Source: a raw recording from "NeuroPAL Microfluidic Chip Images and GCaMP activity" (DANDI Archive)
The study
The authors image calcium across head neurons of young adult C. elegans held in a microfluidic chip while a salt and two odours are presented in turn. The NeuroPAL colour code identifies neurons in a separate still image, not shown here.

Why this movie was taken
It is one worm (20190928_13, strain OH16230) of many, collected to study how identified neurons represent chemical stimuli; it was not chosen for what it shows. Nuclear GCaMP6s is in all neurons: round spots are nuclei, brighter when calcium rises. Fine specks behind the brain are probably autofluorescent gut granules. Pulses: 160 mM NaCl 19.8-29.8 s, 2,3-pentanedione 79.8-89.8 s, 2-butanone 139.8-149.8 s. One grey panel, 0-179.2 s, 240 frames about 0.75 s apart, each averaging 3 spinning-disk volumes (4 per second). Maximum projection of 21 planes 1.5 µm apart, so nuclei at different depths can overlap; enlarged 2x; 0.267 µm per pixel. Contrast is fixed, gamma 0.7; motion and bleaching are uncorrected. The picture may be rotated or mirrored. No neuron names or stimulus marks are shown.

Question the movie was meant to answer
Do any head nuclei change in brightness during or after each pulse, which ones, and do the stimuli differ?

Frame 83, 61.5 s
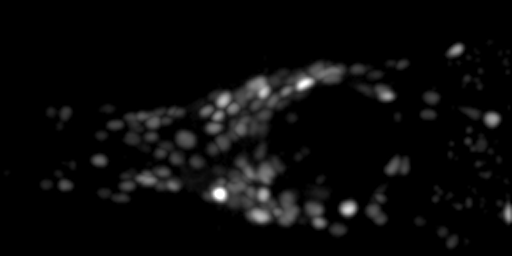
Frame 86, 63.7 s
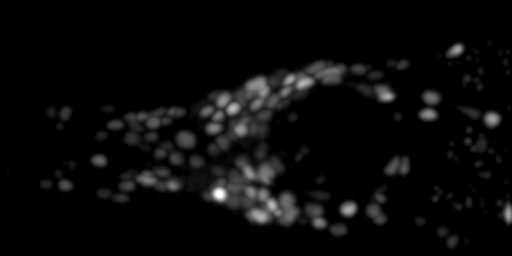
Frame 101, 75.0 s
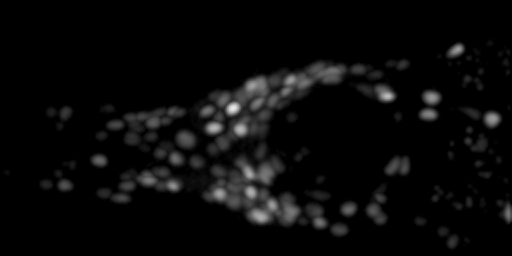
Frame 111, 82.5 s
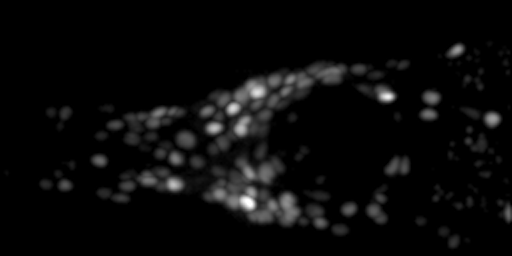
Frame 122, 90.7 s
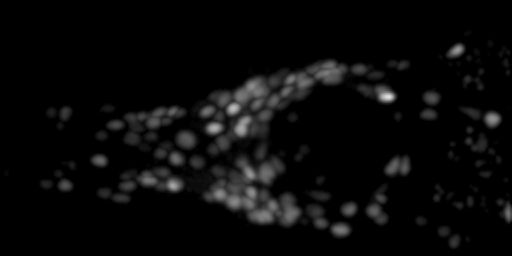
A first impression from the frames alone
One small nucleus fires just before or as the active state ends, but with two different durations. This nucleus is bright and about to fade at 0.0 s, rises by 61.5 s, and is bright again at 142.5 s, each time at the end of the leader's state. At 61.5 s its rise precedes the clear fall of the flank nucleus. The event near 62 s is a burst of a few seconds, whereas the one during butanone is held until about 148 s. A turn or termination neuron is a plausible interpretation (inference). The longer event raises the possibility that the odour prolongs a termination signal.

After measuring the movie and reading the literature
A neuron fires as a brain state ends
In one worm, a small head neuron was lit at all three recorded endings of a long-lasting brain state, two of them seen in full (about 3 and 8 seconds long); the odour present during the longer burst probably did not start it, and whether it lengthened it was not tested.

Two tests that the strong reading needs could not be run: the cell cannot be named, and it has only two complete events, one with odour and one without. Cause is therefore untested.

What is seen: a long-lived brain state switches on and off in this worm. A leader nucleus and several flanks hold a high plateau, then fall as another set of nuclei rises. This resembles the reversal command state of immobilised worms (inference; no behaviour was recorded). A small nucleus at (218,116) is active at 3 of 3 endings of that state, one of them cut off by the clip start. Unmixed from its neighbours it is active only at 0-1.5, 60-64.5 and 139.5-150 s. Its footprint is the same tilted oval in both complete events. Durations are 2.6 and 8.1 s.

Against the reading: the raw trace also swells at 22-60 s, attributed to a rounder second nucleus, but with templates taken from the same movie. The lead is uncertain: the burst precedes flank half-fall by 1-3 s, yet one of four flanks has begun to fall before the target's half-rise in each event. Similar cells in 16006548 also fired twice without a full state ending.

On the odour, the long burst is at its peak at frame 189, when the earliest stimulus-type nucleus is still at baseline, so the exit was probably under way before butanone was sensed. The margin is only one to two frames. The burst declines before the recorded valve closing, but so does a butanone-rising nucleus, (481,143), so the offset decides nothing. In 16006539 three odour-free bursts lasted 9.4-13.6 s and the one during butanone 7.0 s; long bursts need no odour.

Exit-locked nuclei are clear in 2 of 5 other movies, partial in 2, unclear in 1. They were selected for that property and not identified.

Processing: a maximum projection could stack two nuclei, and produced the 22-60 s overlap; three-volume averaging limits timing to 0.75 s; the clip start hides most of event 0. None would create compact bursts in an unsaturated nucleus at two state endings. The leader is saturated and was not used for timing.

The nearest opened paper, PMC7014571, reports SMDV or SMDD rises at every detected AVA fall in immobilised worms; PMC7338056 gives RIV the same kind of role. Only odour prolongation would be new, at about 10%. The source papers could not be opened. The observation holds; a turn- or termination-class neuron is likely (about 70%); a causal role and odour prolongation are not shown.

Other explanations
1. Butanone prolongs a burst that began spontaneously (about 10%). For: the plateau nearly fills the pulse; the one complete odour-free event is three times shorter; decline coincides with that of (481,143). Against: 3 of 3 odour-free bursts in 16006539 are 9.4-13.6 s, and its one butanone burst is the shortest (7.0 s). n = 1, not excluded.
2. Butanone evokes both burst and exit (about 7%). For: half-rise is 0.6 s after the valve. Against: the earliest stimulus-type nucleus follows by one to two frames; no burst at pentanedione or salt, though the worm was then not in the high state, so those pulses are a weak control.
3. Two nuclei stacked in depth produce the two events (about 7%). For: a maximum projection, and a second overlapping nucleus is already inferred at 22-60 s. Against: near-identical tilted footprint.
4. Motion, spill-over or saturation (about 2%). Against: compact footprint, neighbours changing in the opposite direction, unsaturated target. The leader IS saturated, so its apparent late fall was not used; flanks were used.
5. The longer burst accompanies a weaker, shorter exit: (290,79) reaches only about 27, in 141-152 s, before the next high state at about 157 s. Compatible with the best explanation; inference from one event.
6. An unrelated state-modulated neuron without a turning or termination role (remainder, about 4%).

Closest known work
NEAREST: PMC7014571 (opened passages): in immobilised worms all detected AVA falls were coupled to SMDV or SMDD rises; SMD peaks at reverse-to-forward transitions; SMD silencing lengthens reversals. Same: a burst at state exit in an immobilised worm. Differs: named cells, no odour-duration question. Left as new: only the unproven idea that butanone lengthens the burst.
PMC7338056 (opened passages): RIV rises immediately before a turn and decays before it finishes; inhibiting RIV/SAA/SMB or RIV prolongs reversals. Differs: escape and spontaneous behaviour, no odour.
PMC13246447 (opened passages): head-steering neurons fire in sequence around reversal end; SMDV, RMDV and RIV encode turn kinematics and did not respond to octanol. Differs: moving animals, other odour protocol, named cells.
PMC13661047 (opened passages): AVA, RME, SMDD and SMDV clusters under bacterial stimuli. Differs: cluster selectivity, no exit-burst duration.
Kato et al. 2015 was not found in the open collection; known only through citations in the above.

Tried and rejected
- Reading the raw 22-60 s elevation as target firing: rejected by footprint, with the circularity noted above.
- (276,212) as a bilateral partner: later, slower, and mixed with a neighbouring post-state nucleus.
- A second nucleus with the same time course: none above r = 0.43 among those detected.
- A resolved lead over the flanks: not upheld when 10%-fall times are used.
- Early decline as proof against odour dependence: not upheld, because (481,143) declines equally early.
- Naming the cell, or matching it across worms: not possible without colour; views are rotated differently.

